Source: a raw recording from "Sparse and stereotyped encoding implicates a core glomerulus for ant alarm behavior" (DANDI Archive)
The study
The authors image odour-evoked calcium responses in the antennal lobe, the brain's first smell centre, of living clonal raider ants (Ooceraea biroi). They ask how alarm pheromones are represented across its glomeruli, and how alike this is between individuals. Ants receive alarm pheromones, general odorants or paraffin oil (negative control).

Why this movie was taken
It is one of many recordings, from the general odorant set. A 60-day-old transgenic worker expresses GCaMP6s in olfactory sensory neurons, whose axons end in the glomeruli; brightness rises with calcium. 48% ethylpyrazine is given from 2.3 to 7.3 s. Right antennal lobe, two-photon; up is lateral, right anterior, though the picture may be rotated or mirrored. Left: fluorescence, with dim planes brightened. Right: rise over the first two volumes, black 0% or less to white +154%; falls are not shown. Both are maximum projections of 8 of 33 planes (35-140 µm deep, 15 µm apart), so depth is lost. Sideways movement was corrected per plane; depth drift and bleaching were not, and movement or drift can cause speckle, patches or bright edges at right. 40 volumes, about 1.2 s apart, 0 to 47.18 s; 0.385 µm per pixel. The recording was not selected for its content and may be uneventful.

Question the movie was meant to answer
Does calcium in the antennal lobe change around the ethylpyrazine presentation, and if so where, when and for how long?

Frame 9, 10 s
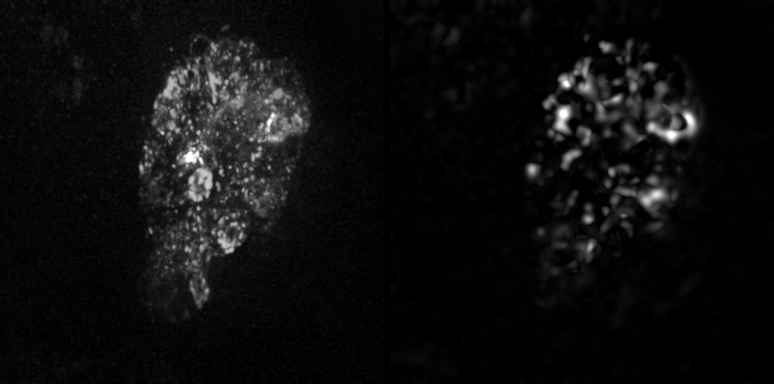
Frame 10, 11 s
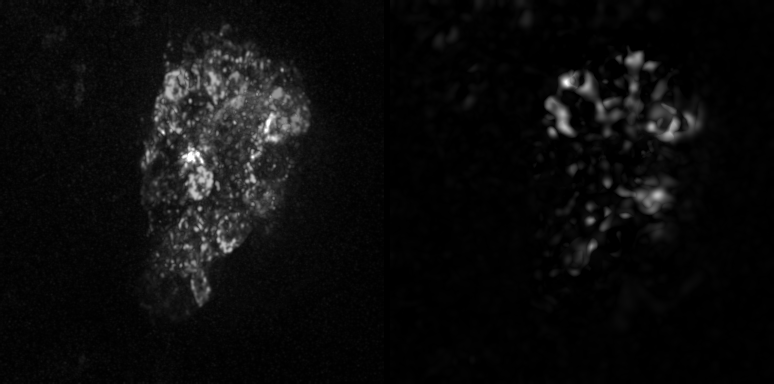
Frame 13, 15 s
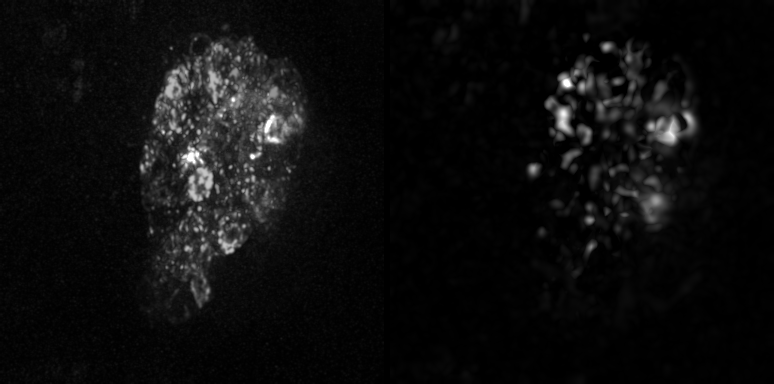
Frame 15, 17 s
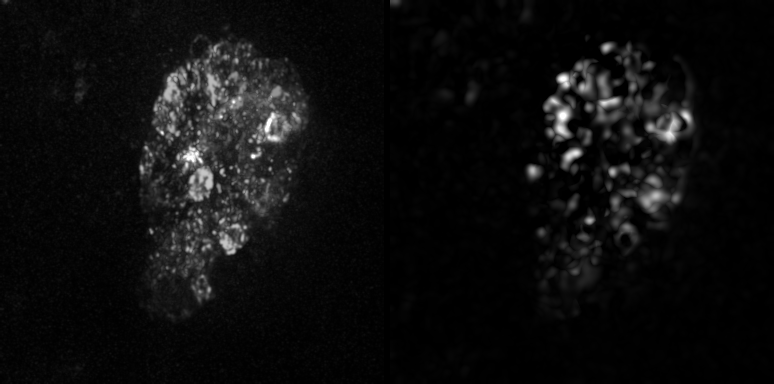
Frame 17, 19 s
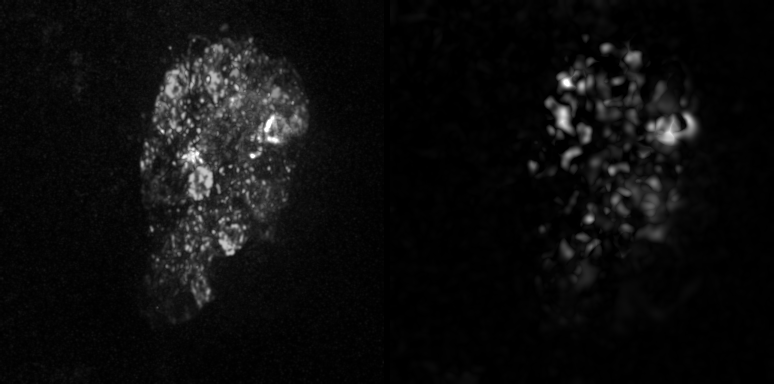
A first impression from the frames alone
Sensory-terminal calcium outlasts a 5 s odour pulse by tens of seconds in one glomerulus. The core brightens near odour offset and keeps brightening to about 15 s. It is still raised at 12, 25-29, 31-33 and 36 s, when the resting anatomy returns. By the note measurements it is about 55-60% above its pre-odour level at 31-33 s and partly declined by 46 s. Depth shifts rearrange the neighbouring rims but do not remove the core signal. GCaMP6s decay alone is normally much shorter than this. Lingering ethylpyrazine, slow receptor shut-off, slow calcium clearance or continued firing could each explain it.

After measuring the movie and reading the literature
Five-second odour leaves long glow in ant glomeruli
In 4 of 4 recordings from three ants, a five-second puff of concentrated ethylpyrazine was followed by a brightening of odour-sensing nerve endings at one spot in the first smell centre that lasted to the end of the 47-second recording, while one ethanol recording from one of these ants showed no such change there; the cause is untested.

What is missing comes first. No odour measurement, spike recording, paraffin-oil trial or full-stack 3D registration was available, so the cause is untested. Nothing here excludes odour lingering at the antenna.

What is seen is a long rise in fluorescence of sensory-neuron terminals. In the main movie the bright core of the anterolateral site is near or below baseline in frames 3-6, +22% at 7.3 s, +51 to +66% at 14.5-26.6 s and +47 to +49% at 31-33 s. Depth drift is large, so I chose a patch on half of the late frames and measured it in held-out frames whose other tissue looked most like baseline. It was +89 to +131%, with the lobe median at -3 to -5%.

Several results count against a simple reading. The whole disc around the core rises only 8-25% over most of that time. At another depth the streak is only +21 to +25%. A patch elsewhere, at (82,174), which follows depth, also passes the held-out test at +52 to +84%. The projection of 8 of 33 planes can therefore produce a false late rise of that size, and display saturation distorts amplitude. Persistence in this one movie is secure to about 36 s.

Repeats carry the claim. The anterolateral rise appears in 4 of 4 ethylpyrazine movies from three ants. In the same ant's second trial, held-out matched frames give +64 to +69% in three of four and +23% in the fourth. Two other ants give +314 to +406%, but never regain their starting depth, so those sizes are not depth-controlled. Sites across ants were matched by eye. A posterior site also rises in all four, less securely; in the main movie it is back to baseline by 44-47 s. Same-ant ethanol is -23 to 0% at three fixed sites in matched frames, though its own best patches reach +34%, the artefact level for that movie. One alarm-pheromone movie has a long rise at another place, so long signals may be general to this preparation.

Indicator decay lasts seconds (established knowledge) and cannot make a signal climb after offset. Lingering odour, slow receptor shut-off, continued firing and slow terminal calcium all remain (inference).

The source paper could not be opened. The nearest paper I opened, the companion PMC11265976, takes its response peak after offset and notes slow decline for 3-hexanone in one glomerulus of old ants, but does not describe ethylpyrazine duration. Prolonged responses are known in carpenter ant projection neurons and in fly sensory neurons at high dose, where lingering odour was also left open. What remains new is narrow: how long this response lasts at these sites in three ants.

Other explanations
Whether it is real: drift or projection alone about 10%; slow brightening or mechanical/air response about 2% (ethanol trial flat at these sites).
If real:
1. Lingering odour, 45%. For: 48% v/v source, slow rise, and a long rise with another odorant in another ant. Against: nothing decisive. Ethanol is no test since it evoked no clear response here. Needs a photoionisation trace.
2. Slow receptor shut-off or odorant held in the sensillum, 25%. For: the rise continues past offset. Against: not separable from 1 here.
3. Slow terminal calcium or continued firing, 25%. For: a Drosophila abstract reports terminal calcium sustained while firing adapts. Against: that concerns long stimuli, not a 5 s pulse. Needs sensillum recordings.
4. GCaMP6s decay alone, under 3%: seconds only (established knowledge), and it cannot make signal rise after offset.
Different end/peak values of two sites in one movie (0.91 and 0.69) do not discriminate, since differing affinity would do the same.

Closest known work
Nearest opened: PMC11265976 (main text and Methods sections). Same: line, indicator, olfactometer, odour, 60-day ants, late peak window, one case of slow decline. Differs: no statement on ethylpyrazine duration or these sites. Left as new: only the duration of the ethylpyrazine response at these sites, in print I could open.
PMC2841603 (opened passages): Camponotus projection neurons, 1 s odours, return over several seconds, some prolonged tonic components. Differs: second-order cells, shorter.
PMC4994068 (opened passages): high-dose odour prolongs Drosophila sensory-neuron firing and terminal calcium; cause left open. Differs: seconds, fly, ethyl butyrate.
PMC5960692 (opened passages): prolonged post-odour class in fly receptor-neuron axons; in most glomeruli positive responses fall fast, within a 20 s recording.
PMC6581506 (abstract opening seen in search only): fly terminal calcium sustained while firing adapts.

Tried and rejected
Whole-disc mean: diluted and weak. Rigid transfer of ROIs from the second trial into the main movie: found no clear anterolateral rise (left panel -6 to +1% at 11-33 s); the transferred ROI centred at (109,271), about 25 px from the active core, because the lobe had shifted. Counted as a failed alignment, and as a reason for caution that the two are the same site. Right panel alone: depth shifts brighten the whole lobe (ethanol frame 18). 'One glomerulus': rejected, a second site rises in 4 of 4 ethylpyrazine movies. Kinetic difference as proof against lingering odour: too weak. A guessed preprint id opened an unrelated paper.

